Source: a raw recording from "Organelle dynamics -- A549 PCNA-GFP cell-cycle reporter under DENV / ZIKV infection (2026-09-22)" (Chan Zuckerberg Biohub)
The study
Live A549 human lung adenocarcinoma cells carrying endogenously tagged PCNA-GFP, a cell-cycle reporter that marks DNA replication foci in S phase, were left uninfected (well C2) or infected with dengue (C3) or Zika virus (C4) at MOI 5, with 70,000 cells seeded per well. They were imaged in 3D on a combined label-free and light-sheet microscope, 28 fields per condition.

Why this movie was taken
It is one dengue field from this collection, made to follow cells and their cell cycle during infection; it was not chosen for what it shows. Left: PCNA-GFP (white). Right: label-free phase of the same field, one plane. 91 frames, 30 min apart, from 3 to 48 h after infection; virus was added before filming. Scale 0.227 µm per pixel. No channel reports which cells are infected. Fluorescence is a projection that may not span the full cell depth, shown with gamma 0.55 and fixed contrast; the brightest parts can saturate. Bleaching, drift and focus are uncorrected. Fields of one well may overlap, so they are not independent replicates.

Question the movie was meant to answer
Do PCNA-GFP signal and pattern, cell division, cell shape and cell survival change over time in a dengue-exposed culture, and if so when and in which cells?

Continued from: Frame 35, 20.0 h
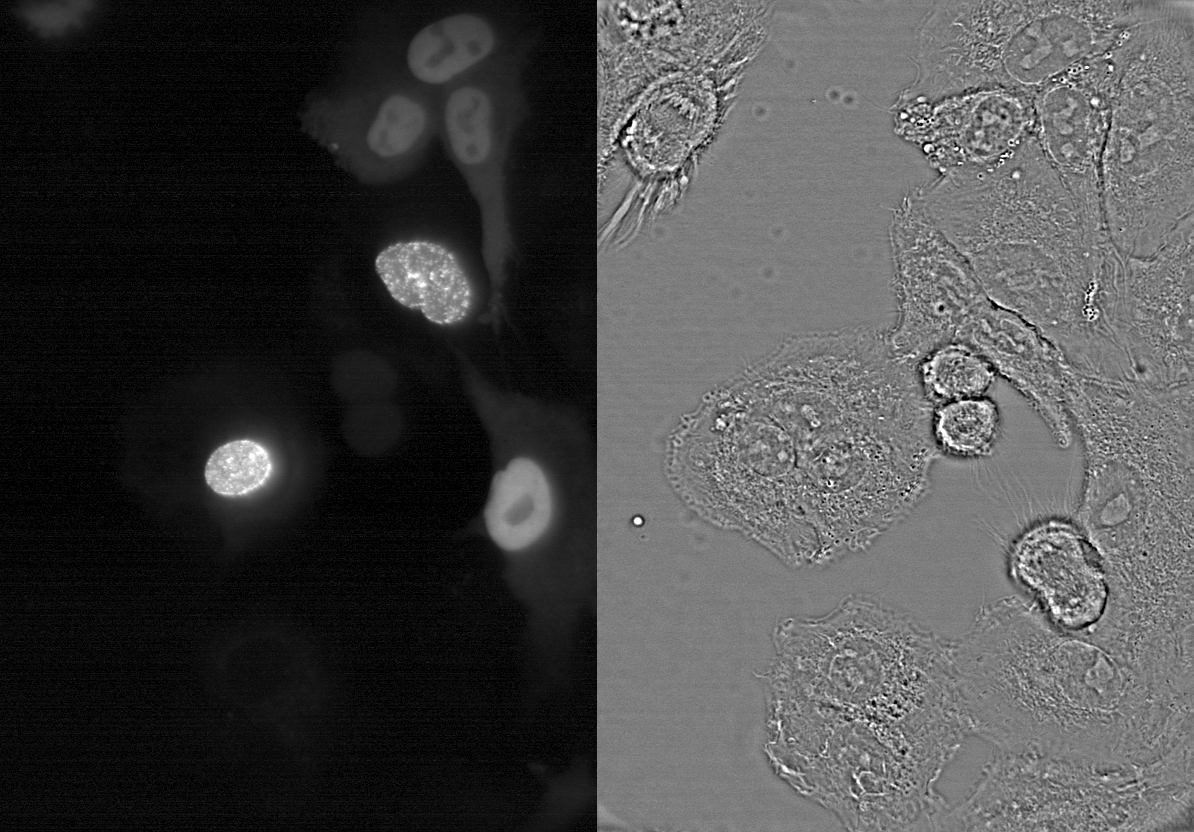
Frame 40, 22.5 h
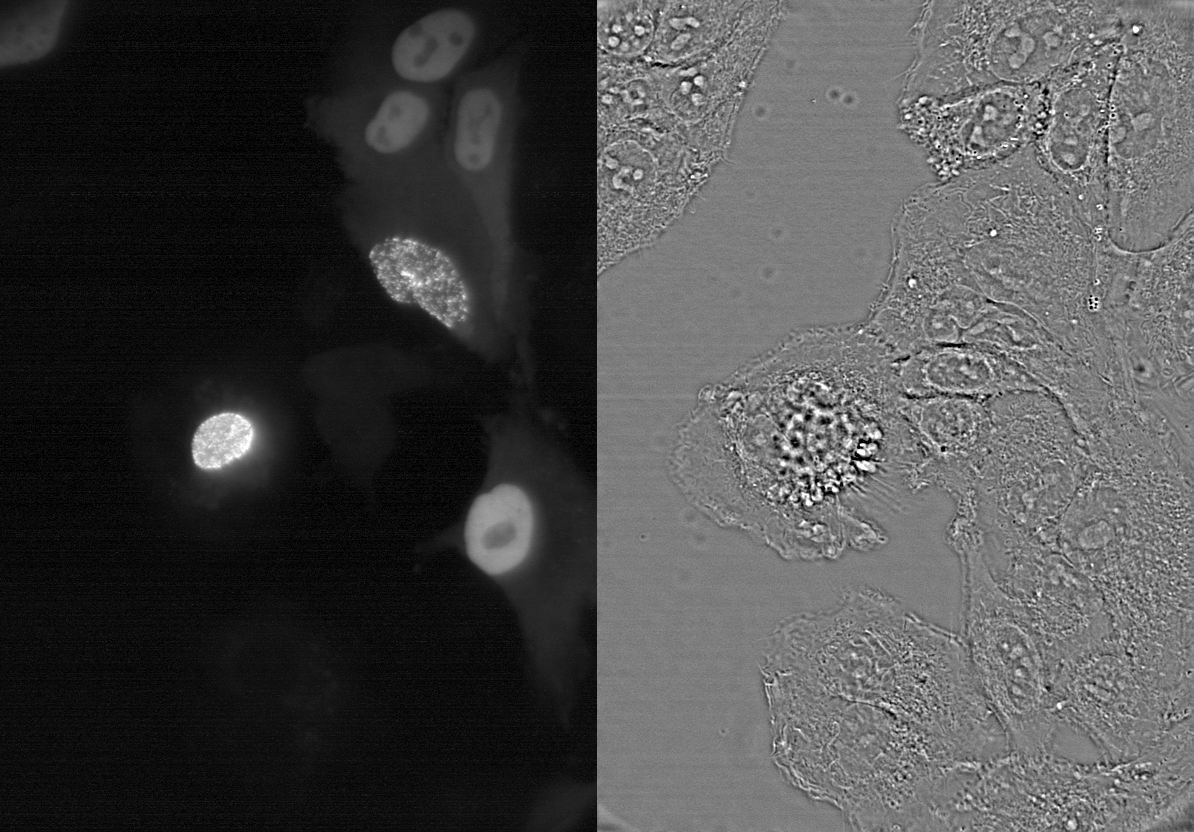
The brightest PCNA cell abruptly rounds and blebs between 22.0 and 22.5 h, probably starting apoptosis. Its slightly smaller nucleus still holds PCNA foci 16.5 h after entering S phase, which argues against mitotic rounding. Death is not yet proven, as my earlier misreading of a blebbed cell warns; dengue, replication stress and light damage are all possible causes.

The upper-cluster S-phase cell runs into trouble in two steps. From 20.5 h most of its foci fade into a raised, even nucleoplasmic signal, leaving one central cluster bright, as if clamps had come off most replication sites. Then it probably ruptures its nuclear envelope: the nucleus pushes out a small PCNA-filled bulge at 22.0 h, and by 22.5 h the bulge has gone and PCNA-GFP fills the cytoplasm. The soluble pool has apparently leaked out, and many sharp foci stand out again in a darkened nucleoplasm, so DNA-bound clamps persist or have reloaded.

Mitosis continues nearby: the indented cell and the upper-left anaphase cell divide by 20.5 h, and a second upper-left cell, rounded around a plate at 20.5 h, has daughters by 21.0–21.5 h. A PCNA-poor cell, flat at 21.0 h, shows a metaphase-like plate at 21.5 h, a thin bridge between daughters at 22.0 h, and flat daughters by 22.5 h. The formerly blebbed cell's daughters also spread.

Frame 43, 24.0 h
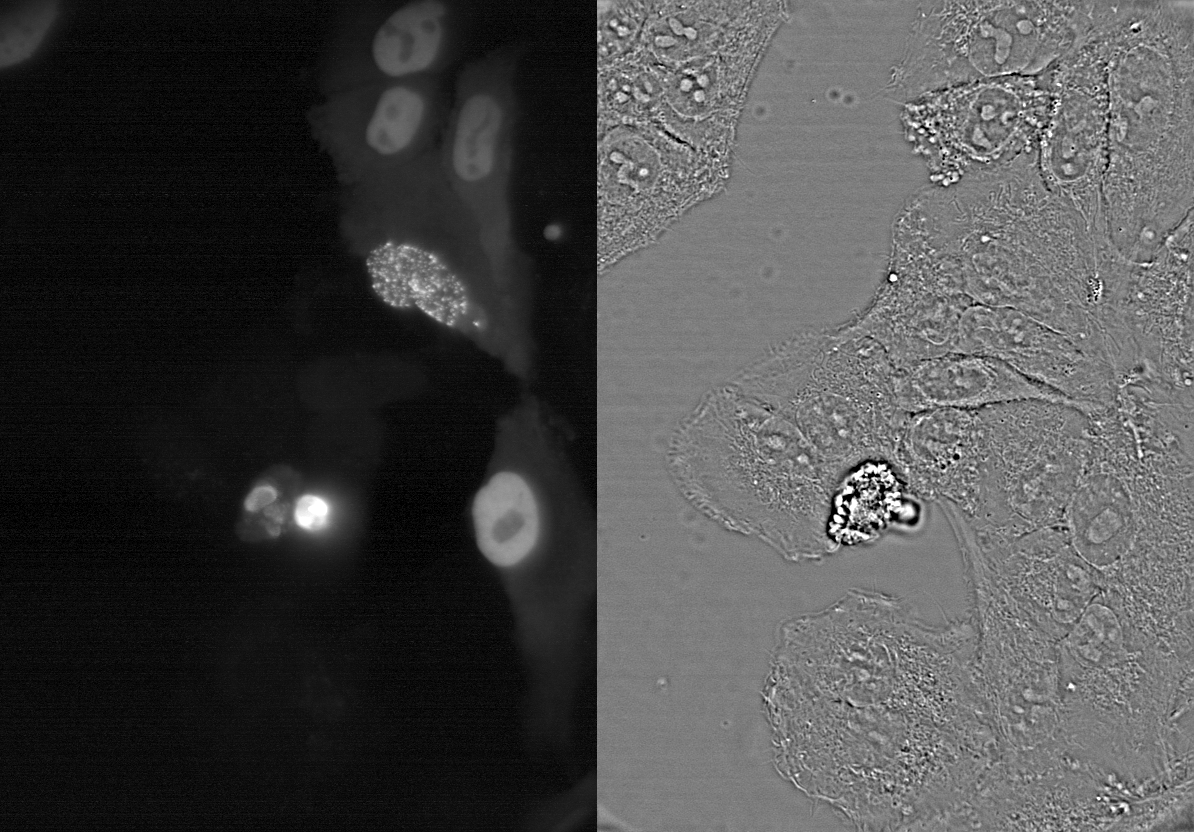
The brightest PCNA cell now dies by apoptosis, confirming the suspicion from 22.5 h. By 23.0 h its oval, focus-filled nucleus has broken up and its body has shrunk to a tight blebbing ball. By 23.5 h PCNA-GFP sits in several smooth, separate bodies, as expected when caspases dismantle lamina and chromatin while actomyosin tears the nucleus apart. At 24.0 h the brightest body matches a round bleb on the corpse, so much of its protein is still enclosed and early lysis is unlikely. Its neighbours stay flat and occupy the vacated ground. It died in or very soon after S phase; the trigger remains unknown.

The upper-cluster cell survives with persistent foci and cytoplasmic PCNA. A small PCNA-containing body with its own bright spot appears beyond its nuclear tip by 23.5 h, probably herniated chromatin, which supports envelope rupture. PCNA has not visibly been re-imported, suggesting slow or failed repair.

The lower neighbour retracts its side process but still shows no foci.

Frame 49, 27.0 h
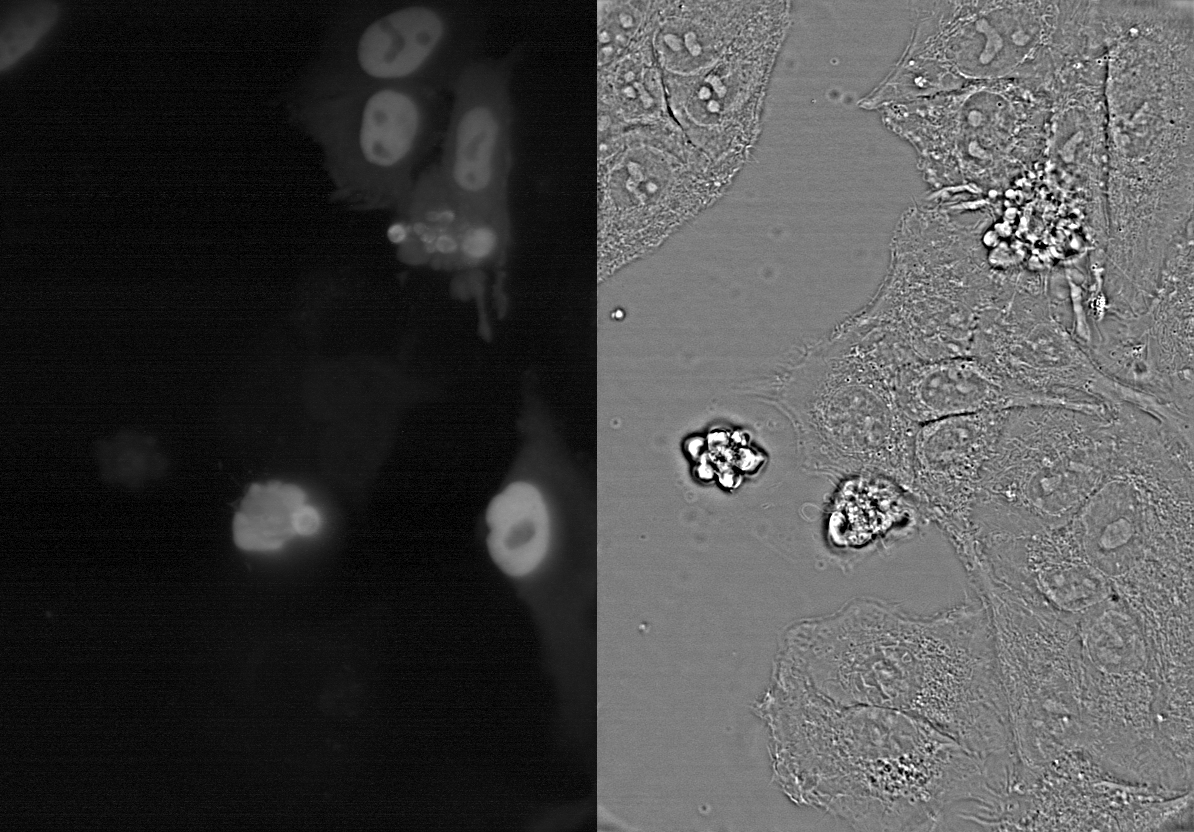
Cell death now spreads to two more cells. The upper-cluster S-phase cell keeps its PCNA foci through 26.5 h, about 19.5 h after entering S phase. They become somewhat coarser and more separate, and bright spots persist in its herniated body, so it had not visibly finished replicating. By 27.0 h the nucleus has broken into smooth PCNA bodies inside a blebbing cell on retraction fibres, consistent with rapid apoptotic execution. Its long S phase and earlier envelope rupture suggest replication stress or DNA damage; a viral contribution cannot be tested here.

A PCNA-poor neighbour of the first corpse collapses by 24.5 h, then stays rounded and becomes coarsely lobed by 27.0 h, probably also apoptotic; its cycle stage is unreadable. In the first corpse, the brightest body dims between 26.0 and 26.5 h as PCNA-GFP fills the rest, suggesting that an internal barrier failed while much of the protein remained enclosed.

Surrounding cells stay spread, and the lower neighbour remains smooth and notched.

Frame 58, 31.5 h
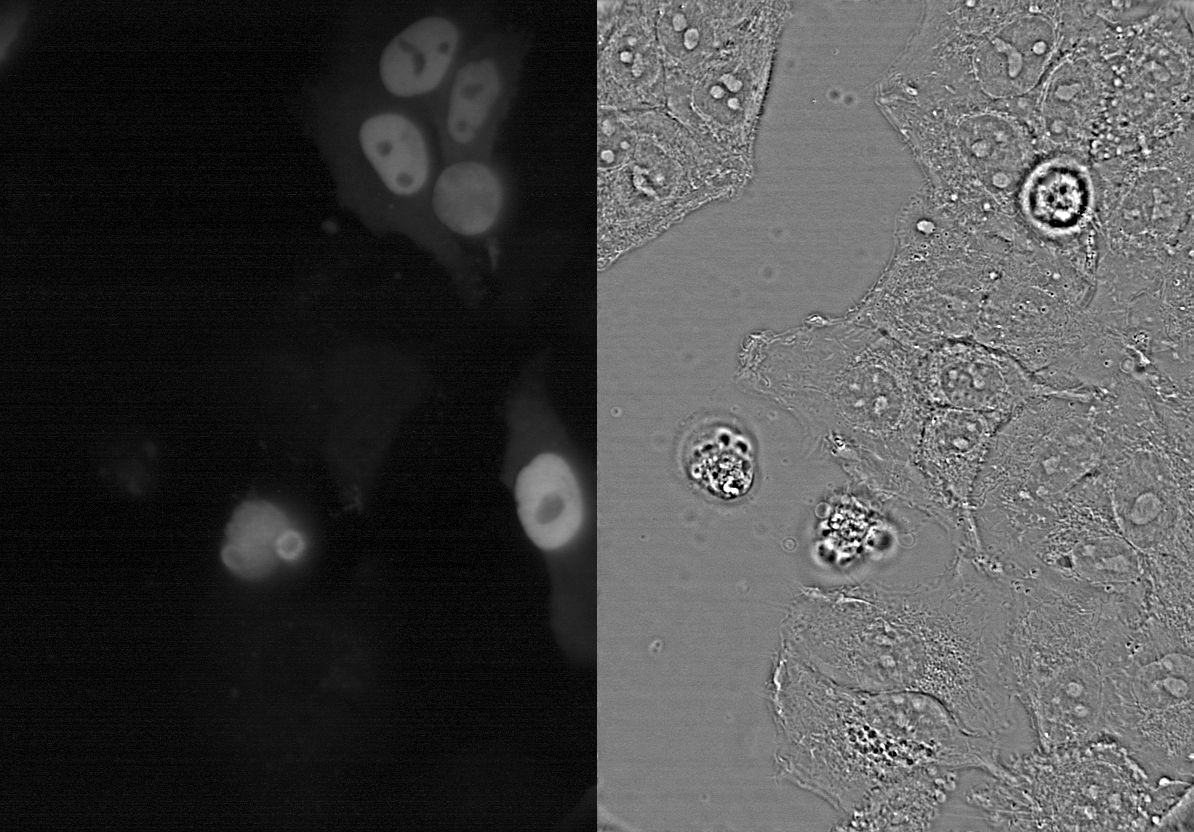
Division has not stopped: a PCNA-poor cell beside the upper cluster goes through mitosis at 29.5–30.5 h. Flat at 29.0 h, by 29.5 h it is a sphere on radiating retraction fibres with two chromosome bands inside, as in anaphase. It is pinched into two lobes at 30.0 h and re-spreads as blebbed daughters by 30.5 h, flat by 31.5 h. Dengue exposure therefore still permits mitosis in this cell, whose infection status is unknown.

The corpses pass from blebbing apoptosis into late breakdown, as expected in culture when no phagocytes clear them. In the upper-cluster corpse, PCNA still sits in many small, ring-like bodies and one bright lobe at 28.0 h. By 29.0 h its blebs have merged into a smooth sphere, and by 31.5 h PCNA-GFP fills it almost evenly. Internal barriers have probably failed and the cell has swollen, but retained signal argues against complete lysis. The PCNA-poor corpse goes further: a pale swollen margin surrounds its granular core at 30.0 h, then vacuoles appear and its faint PCNA dims, suggesting secondary necrosis and leakage.

Other survivors stay spread, and bright nuclei show no clear foci. The lower neighbour, 28.5 h without visible foci, is most likely held in a prolonged G1 or arrested. No new death is evident.

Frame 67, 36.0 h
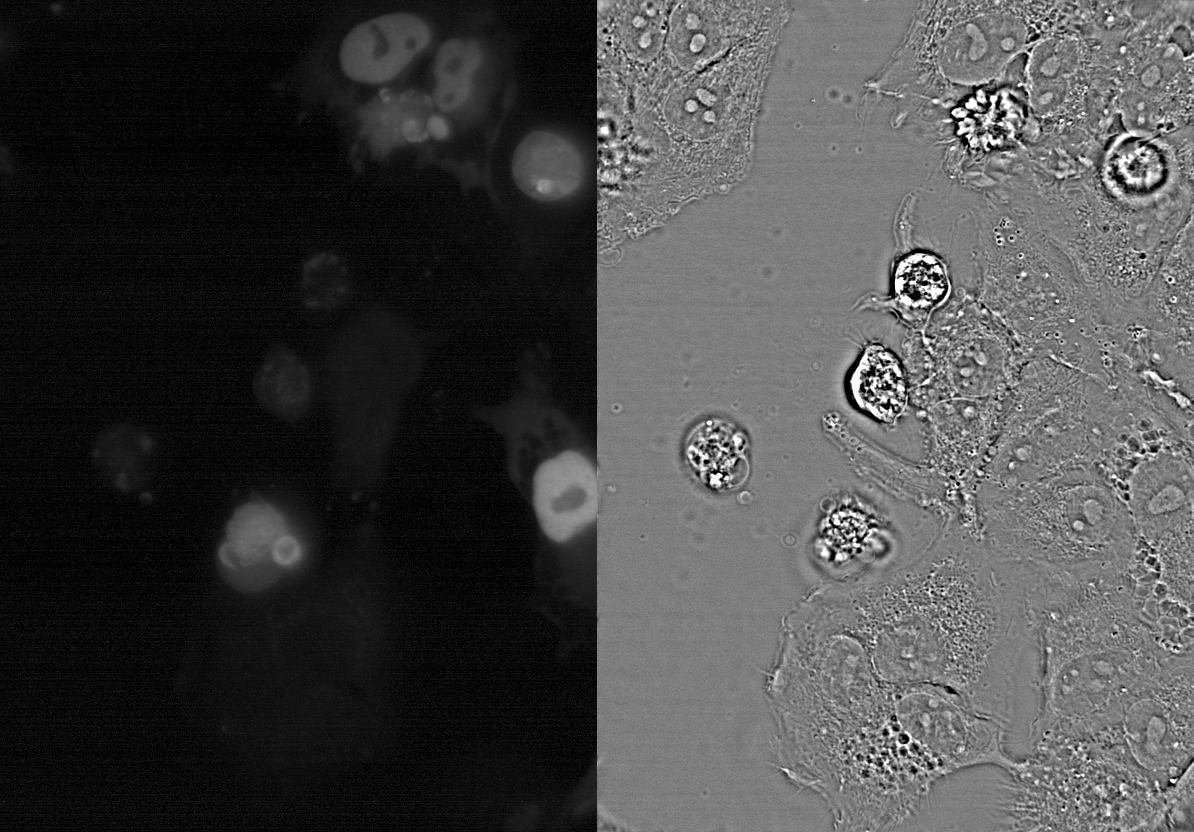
Cell death now comes in a wave, with four spread cells collapsing within about three hours. Two PCNA-poor cells at the island's free edge are blebbing by 32.0 h and compact into rounded corpses by 35–36 h; their faint PCNA-GFP appears mainly because they thicken. A cell in the upper-left island follows by 33.0 h. The PCNA-bright cell at the upper cluster's lower edge is still flat at 34.0 h, but by 34.5 h its nucleus has split into smooth bodies, consistent with apoptosis. It showed no foci beforehand, so visible S-phase trouble is not a general prerequisite for death. The timing fits dengue cytopathic effect, but light damage needs the uninfected control.

The brightest survivor keeps smooth nuclear PCNA while, by 35–36 h, vacuoles surround its nucleus and exclude PCNA from its cytoplasm. Swollen ER, endosomes or lysosomes are possible, and its fate is open. The older spherical corpse rolls away, having lost firm adhesion. No division is evident.

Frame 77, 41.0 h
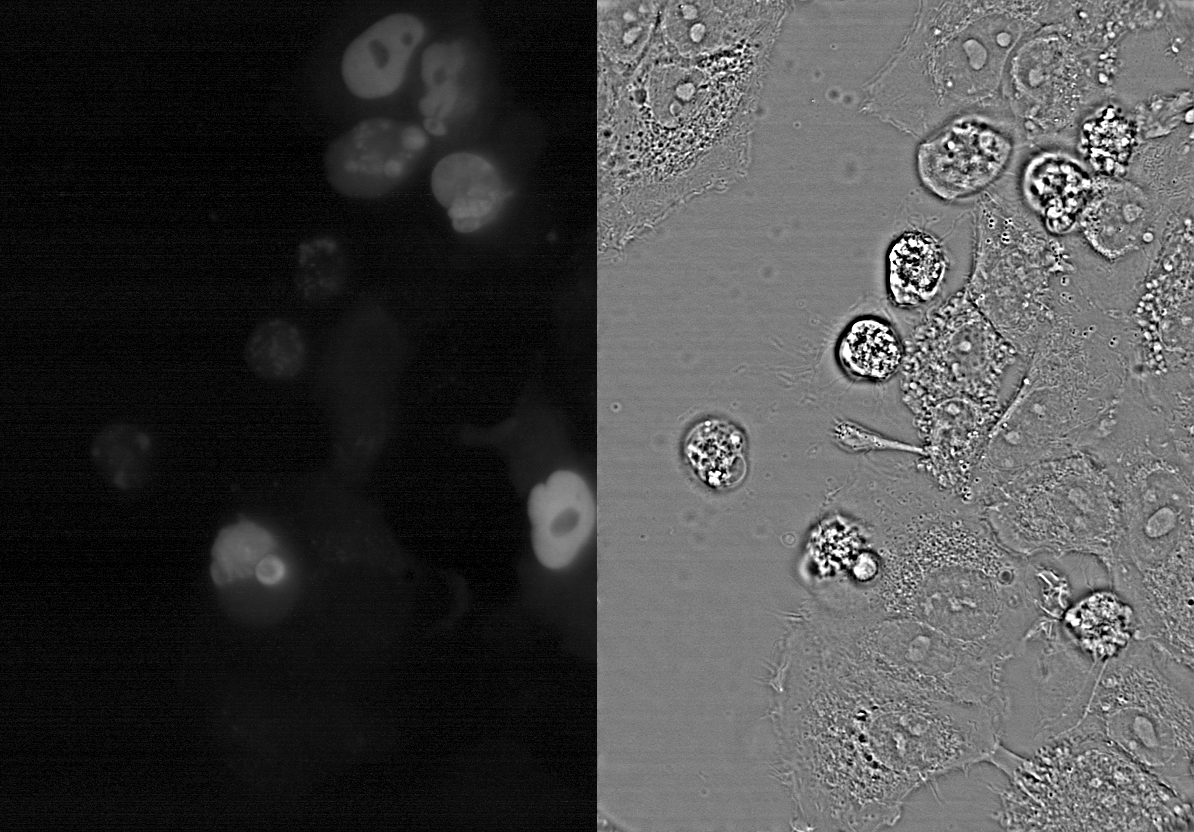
Death now takes two more cells within about an hour, while the brightest survivor recovers from its vacuolation. A PCNA-poor cell at the lower right is still flat at 38.5 h, blebs on retraction fibres by 39.5 h and is compact by 40–41 h. A second PCNA-poor cell, beside the older spherical corpse, is spread and granular until 40.0 h, collapses into a blebbing mass by 40.5 h and is a compact ball at 41.0 h. Both are probably apoptotic, and a third blebbing cell shows at the lower field edge from 39.0 h.

The survivor's perinuclear vacuoles shrink through 37.5 h and are gone by 38.5 h, when PCNA-GFP fills its cytoplasm evenly again. The swelling was therefore reversible, and fluid-filled endosomes or ER are likelier than an irreversible death programme. Its nucleus stays smooth, without visible S-phase foci. Vacuoles also thin out in the lower island but accumulate around a nucleus at the upper left, so this stress response is not synchronized.

The upper-cluster cell that died at 34.5 h follows the earlier course, losing its blebs and swelling into a smooth oval by 39.5 h, with PCNA bodies inside a diffuse pool. Beside it, a surviving nucleus becomes more lobed, possibly herniating, although corpse fragments could overlap it. No division is evident, and a viral cause remains untested.

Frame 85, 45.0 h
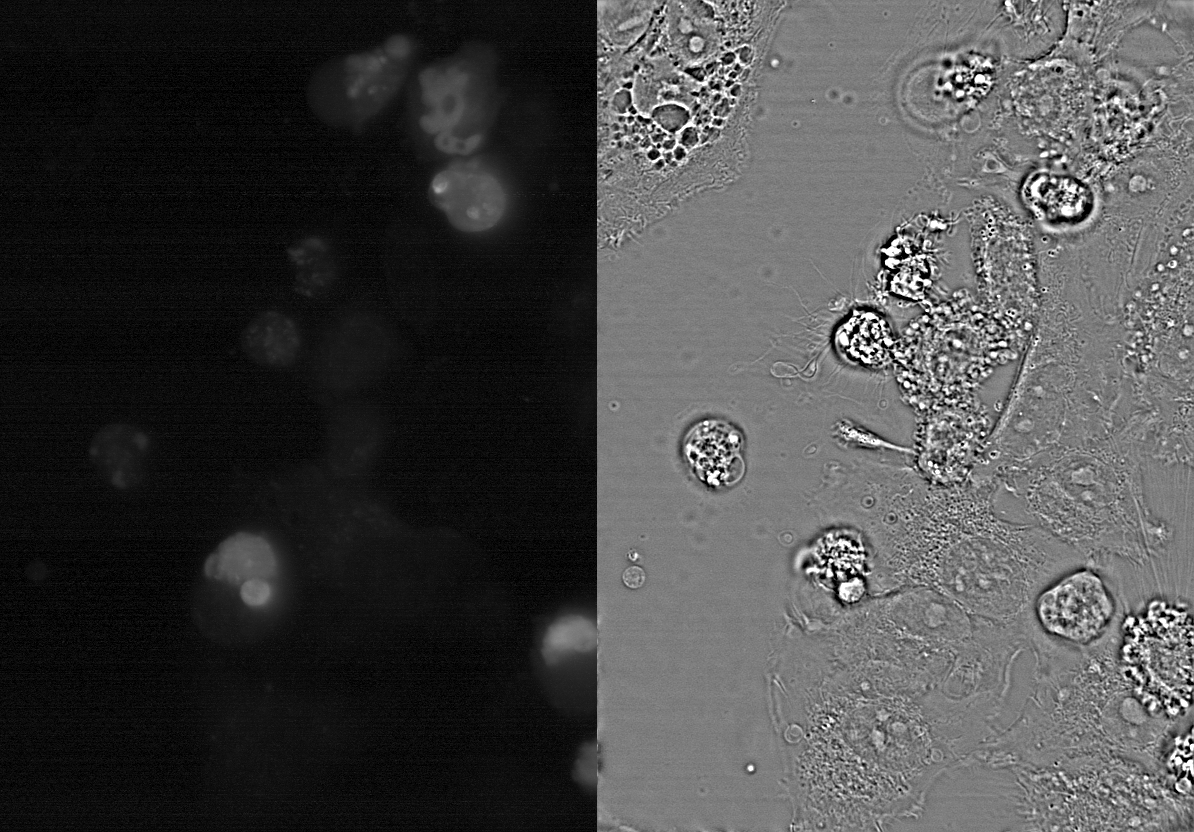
Apoptosis probably now takes the brightest survivor, so its earlier recovery from vacuolation was only temporary. Its nucleus stays flat and smooth around a dark nucleolus through 44.5 h, without S-phase foci, as its upper process thins. By 45.0 h the cell is a coarsely blebbing ball with PCNA-GFP in one compact cap and a diffuse remainder, and a second blebbing cell appears below it. The upper cluster's smooth, bright nucleus has already gone the same way: intact at 42.5 h, by 43.0 h it is brighter separate lumps in a contracted, blebbing body at the field edge, probably apoptotic, and then it leaves the field.

The upper-left cell stays spread while its vacuoles enlarge and crowd around its nuclei, probably by fusion and fluid uptake into endosomes or swollen ER. The cell that died at 34.5 h breaks down further: its smooth oval turns granular by 42–42.5 h, drifts, and by 44.5 h has a pale swollen margin around a core that still holds small PCNA bodies, consistent with secondary necrosis. The older spherical corpse keeps its PCNA-GFP at a similar level, so it has not lysed. Another PCNA-poor corpse crumbles. The lobed nucleus becomes more contorted and pinches off a lower lobe although its neighbouring corpse has drifted away, favouring real deformation. No division is evident, and infection remains unreadable.

